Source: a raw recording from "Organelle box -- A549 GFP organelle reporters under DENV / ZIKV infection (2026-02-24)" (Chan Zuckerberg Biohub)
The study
Live human A549 lung adenocarcinoma cells, each well carrying one GFP-tagged organelle marker, are imaged in 3D every 6 h on a spinning-disk confocal. Conditions are two uninfected replicate wells, dengue virus and Zika virus. For this marker there are 17 uninfected fields (wells A5, B5), 9 dengue (C5) and 9 Zika (D5).

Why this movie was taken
It is one uninfected control field, from well B5, and was not chosen for what it shows. Left: GFP-RAB11A, a marker for recycling endosomes, as a maximum projection that may not span the cells' whole depth, reduced in size, with gamma 0.7 and fixed contrast; the brightest parts can saturate. Right: label-free phase of the same field, one plane, reconstructed from brightfield. Scale 0.352 µm per pixel. Only 4 frames, at 0, 6, 12 and 18 h after the first frame; cells can move, divide or detach unseen between them. The predicted nucleus and membrane channels are not shown. No correction for bleaching, drift or focus was added. Fields of one well may overlap and are not independent replicates.

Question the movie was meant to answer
Without virus, how do the RAB11A signal and the cells' number, shape and arrangement compare across 18 h, as a baseline for infected wells?

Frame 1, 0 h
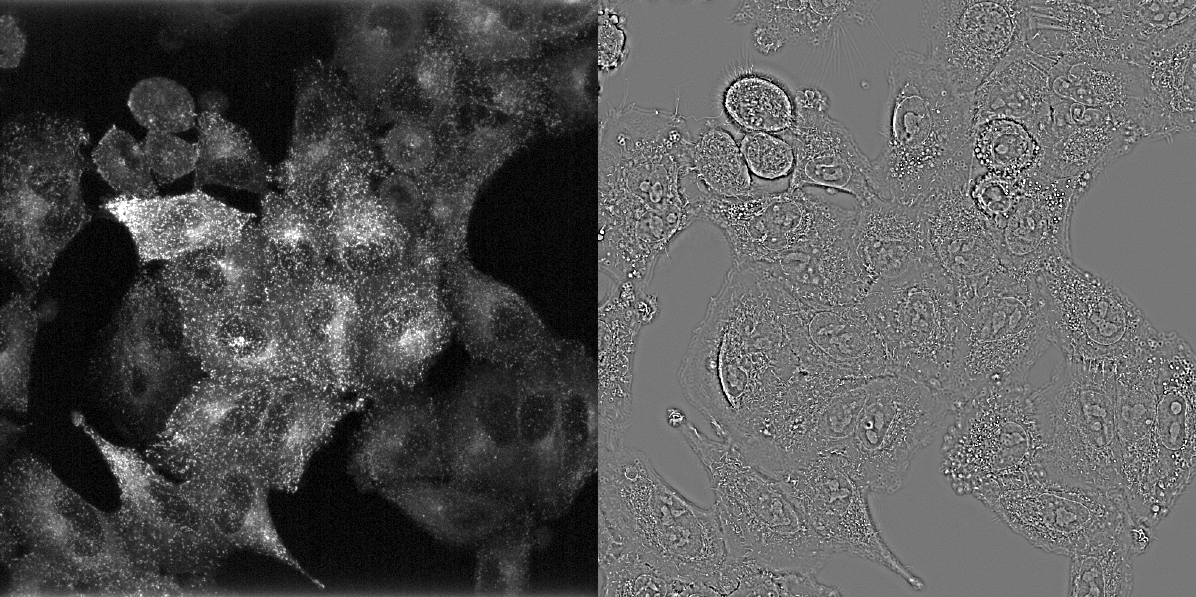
These A549 cells, a line derived from lung adenocarcinoma, are spread as a flat, incomplete epithelial sheet and keep a recycling system running in nearly every cell. RAB11A is a small GTPase which, when GTP-bound, sits on recycling endosomes and recruits effectors and motors. From other work, dynein draws these carriers toward the centrosome, while myosin Vb probably tethers a peripheral RAB11A pool to cortical actin (PMC2533098); the pathway returns receptors and adhesion proteins to the surface. Viruses can exploit or disturb such traffic, so this uninfected field asks how much the system varies over 18 h on its own.

The spread cells now show both expected pools: fine RAB11A puncta throughout the cytoplasm, and denser patches beside dark nuclei, probably pericentrosomal recycling compartments. One cluster appears to lie over a nucleus, as the projection merges heights. Signal differs greatly between neighbours, most likely reflecting unequal GFP-RAB11A levels rather than different recycling rates. The sheet is subconfluent, with about a fifth of the field cell-free and a few cells drawn into narrow processes at its edges. Three thickened cells, two fully rounded and one flatter, cluster together with hazier RAB11A signal and no clear nucleoli; they could be entering division, newly divided or poorly attached, and one frame cannot decide. Elsewhere two granular rounded cells sit side by side on the sheet with visible nuclei, so they are probably not mitotic. Most others look flat and intact, with visible nucleoli.

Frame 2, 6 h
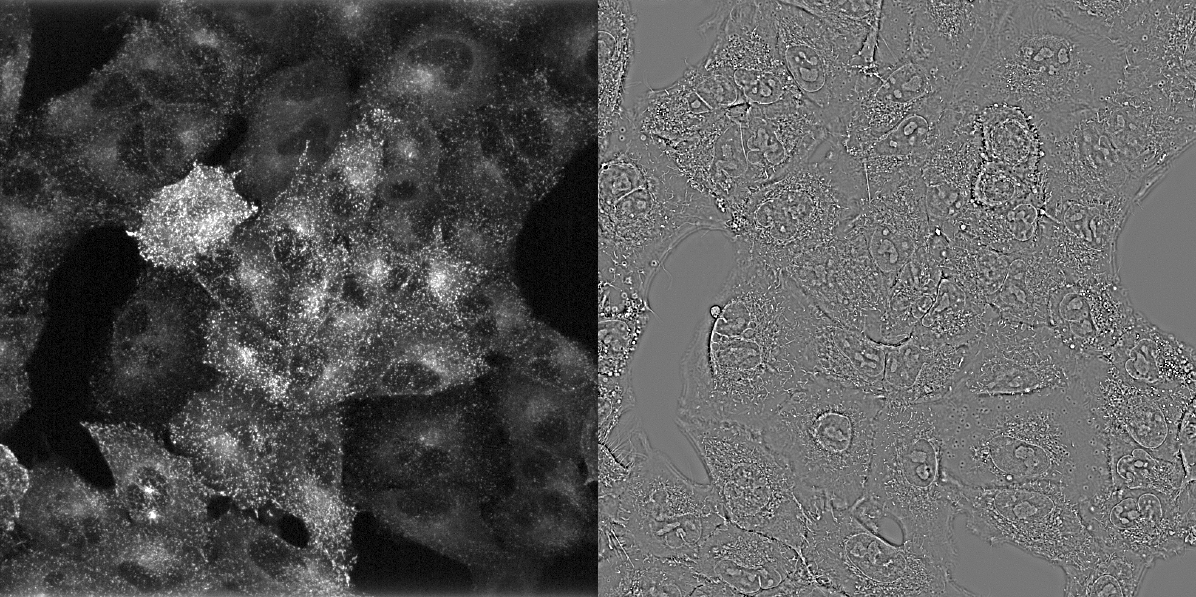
The sheet is closing up by spreading and probably by division, while RAB11A recycling keeps its two-pool layout: the cell-free share has fallen from about a fifth of the field to about 8%. The three rounded cells are gone, and a tight group of flat cells with visible nuclei and straight shared borders now fills that area. This favours mitotic or newly divided cells that respread, though detachment or migration during the unseen 6 h remains possible. The two granular, rounded cells persist, so rounding here is not always brief mitosis.

A weakly labelled cell now meets brighter neighbours along a straight edge where there was a gap, and the long process that trailed into that gap is no longer visible. The brightest cell has changed from an elongated outline, about 47 by 23 µm, to a compact, spiky-edged one of about 42 by 29 µm. It has not clearly shrunk: its area, roughly 800–1,000 µm², and its RAB11A signal per area are about the same, so this is a change of shape, and one nucleus is visible. Most other cells keep scattered puncta and juxtanuclear patches. One cell has two intense foci about 9 µm apart, perhaps RAB11A endosomes around separated centrosomes, but it is flat and a nuclear shadow surrounds one focus, so it is not in mitosis with an open nucleus.

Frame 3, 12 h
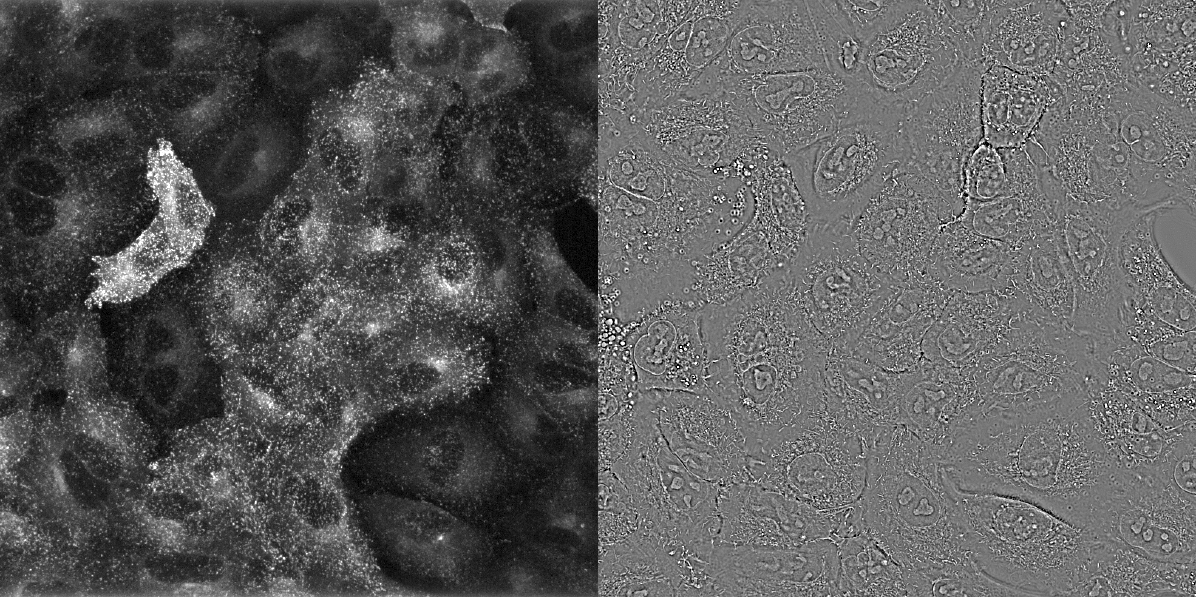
The sheet has now nearly sealed: the broad gap on one side is covered, the opposite gap is reduced to a sliver, and less than 1% of the field remains cell-free. Neighbours probably crawled and spread into this space by actin-driven protrusion. Division probably added cells, but none is caught in mitosis here.

RAB11A recycling keeps its peripheral puncta and juxtanuclear patches, and strongly and weakly labelled cells still meet at sharp borders, as expected if brightness reflects expression. The brightest cell has changed from compact to a crescent about 65 µm long, with spiky ends and dense puncta. It showed one nucleus before; two nuclei now lie about 23 µm apart in it, with separate dense RAB11A areas near each. Its nucleus has therefore probably divided unseen in the last 6 h, leaving either two tightly apposed daughters or one binucleate cell. The dim cell beside it, by contrast, has two nuclear shadows with a RAB11A patch between them, probably a binucleate cell with a shared recycling compartment. Another large cell near the former gap also has two abutting nuclei beside one RAB11A patch, so binucleate cells may be an ordinary part of this culture.

The two granular rounded cells now look angular, with nuclei still visible and thin processes, which argues against simple death. Clustered round bodies near the former gap could be debris, blebs or vacuoles. The earlier two-focus cell cannot be traced, so its division remains unproven.

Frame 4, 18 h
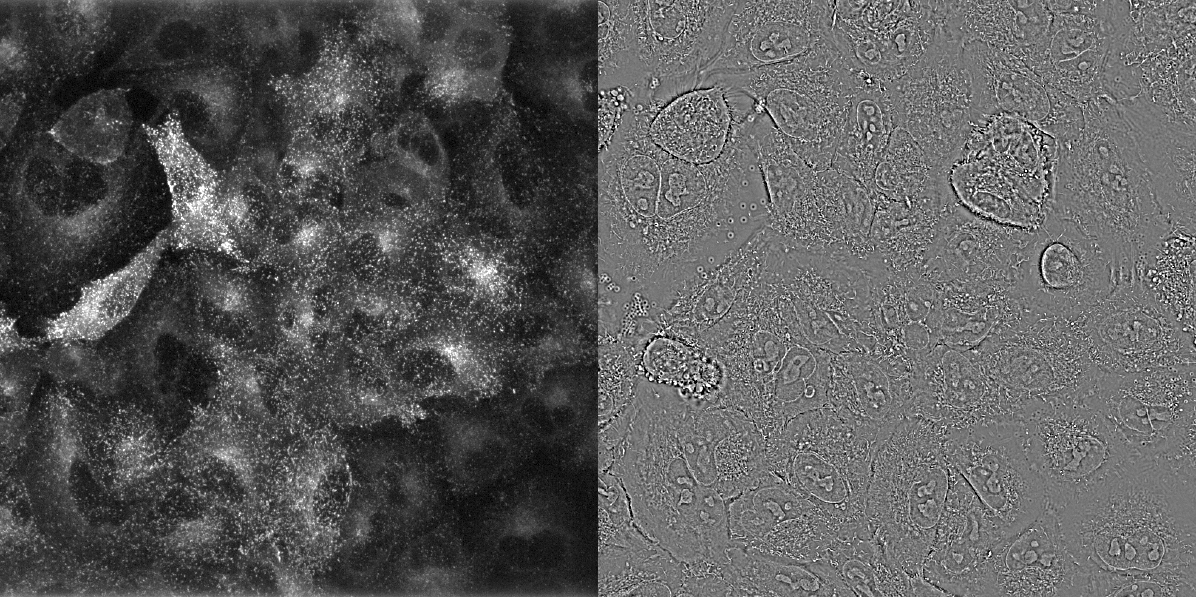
The sheet is now essentially closed, with the last sliver of gap covered, but its cells keep rearranging rather than settling. The brightest RAB11A crescent has drawn out into a broad, spiky cell body and a spindle-shaped one, joined by a narrow neck. Each holds one nucleus and its own dense RAB11A patch, and the nuclei are about twice as far apart as before, so two cells, probably sisters, now seem likelier than one binucleate cell. They are probably pulling apart by opposed crawling, though a single cell stretched in two directions is not excluded. The dim neighbour still holds two nuclei close together, as expected of a binucleate cell.

Where the two angular cells lay, a large, thick-edged mass now stands above the sheet. RAB11A outlines two bodies side by side within it, each with its own nuclear shadowing, so those cells have probably piled together rather than fused. Elsewhere a cell about 27 µm across has rounded up on fine retraction fibres, with RAB11A along its edge and no visible nucleus or nucleoli. It is the best mitotic candidate here, though poor attachment would look similar. A smaller smooth-edged oval is probably not a round cell: it contains nucleolus-like bodies and sits beside a RAB11A patch within a flat cell, as a bulging nucleus would. A compact, blebby cell near the former gap, its nucleus still visible, may be dying.

Across 18 h, RAB11A keeps its puncta and juxtanuclear patches without uniform loss or collapse; its mean signal over cell-covered area has changed by less than 2%. Infected wells must therefore be judged against considerable uninfected variation in shape and brightness.

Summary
RAB11A, a small GTPase, directs carriers that return internalised proteins to the cell surface. In other work, these carriers gather near the centrosome by dynein, while myosin Vb holds some at the cortex (PMC2533098). Here, most A549 cells show both expected pools: scattered puncta and denser juxtanuclear patches. This layout persists from 0 to 18 h, although static projections cannot measure recycling rate.

At 0 h, the epithelial sheet has broad gaps, about a fifth of the field, and three clustered rounded or thickened cells. By 6 h, gaps cover about 8% and flat cells occupy that cluster's site, compatible with respreading, perhaps after division, or with replacement by neighbours. Cells nearly close the sheet by 12 h (under 1% open) and essentially complete it by 18 h, probably by crawling, spreading and some proliferation. Dark RAB11A regions then mostly mark weakly expressing cells, since phase shows cells there. The brightest cell goes from elongated (0 h) to compact (6 h), each time with one nucleus and little change in area, then to a crescent with two nuclei (12 h); two joined bodies lie there at 18 h. A few cells round up, form a raised mass or look blebby, while most stay flat.

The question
The movie answers this partly. All four frames show that RAB11A puncta and juxtanuclear patches persist without virus, with strong cell-to-cell differences. Mean RAB11A signal over cell-covered area changes by less than 2%, and the area share of bright puncta only from about 5.5 to 5.1%. Only about 0.2% of pixels saturate, but bleaching offset by new expression, or changes in cell thickness, could hide in a steady mean. Comparing 0 with 18 h shows the clearest change: an open sheet becomes continuous and its cells rearrange. A rough hand count of nuclei, edges included, rises from about 45 to 54 at 6 h and 60 at 12 and 18 h, but division, immigration and loss cannot be separated at 6 h intervals. Shape varies widely even uninfected, including spiky, rounded, binucleate and blebby cells. Three other uninfected fields behave alike, gaps falling from about 28–37% to 1–5% while mean signal changes by −4 to +7%. These few fields are not a full baseline range, and infected wells should be compared at similar crowding.

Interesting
1. The brightest cell probably divided between 6 and 12 h: it has one nucleus at 0 and 6 h, two nuclei with separate RAB11A patches at 12 h, and two bodies joined by a neck at 18 h. RAB11 and its effector FIP3 enter the midbody and support abscission in other cells (PMC3310825), so the neck could be a late bridge, or simply adhesion or overlap. Confidence is moderate for sisters, low for a bridge. Imaging every 5–10 min with tubulin and midbody markers would test this.

2. The dim cell beside it appears to hold two close nuclei from 6 to 18 h, with RAB11A between them at 12 h, and a second large cell has two abutting nuclei beside one RAB11A patch at 12 and 18 h. They may be binucleate cells, each sharing one recycling compartment; confidence is moderate. Membrane, DNA and centrosome labels in 3D would exclude tightly apposed cells.

3. Two granular cells stay adjacent from 0 to 12 h, and a raised mass occupies their site at 18 h. RAB11A outlines two bodies side by side in it, which favours clumping over one cell having entered the other (entosis); confidence is low to moderate. 3D membrane imaging with a death dye would distinguish these, and ROCK inhibition, which weakens entosis in other tumour cells (PMC7026421), would test the second.

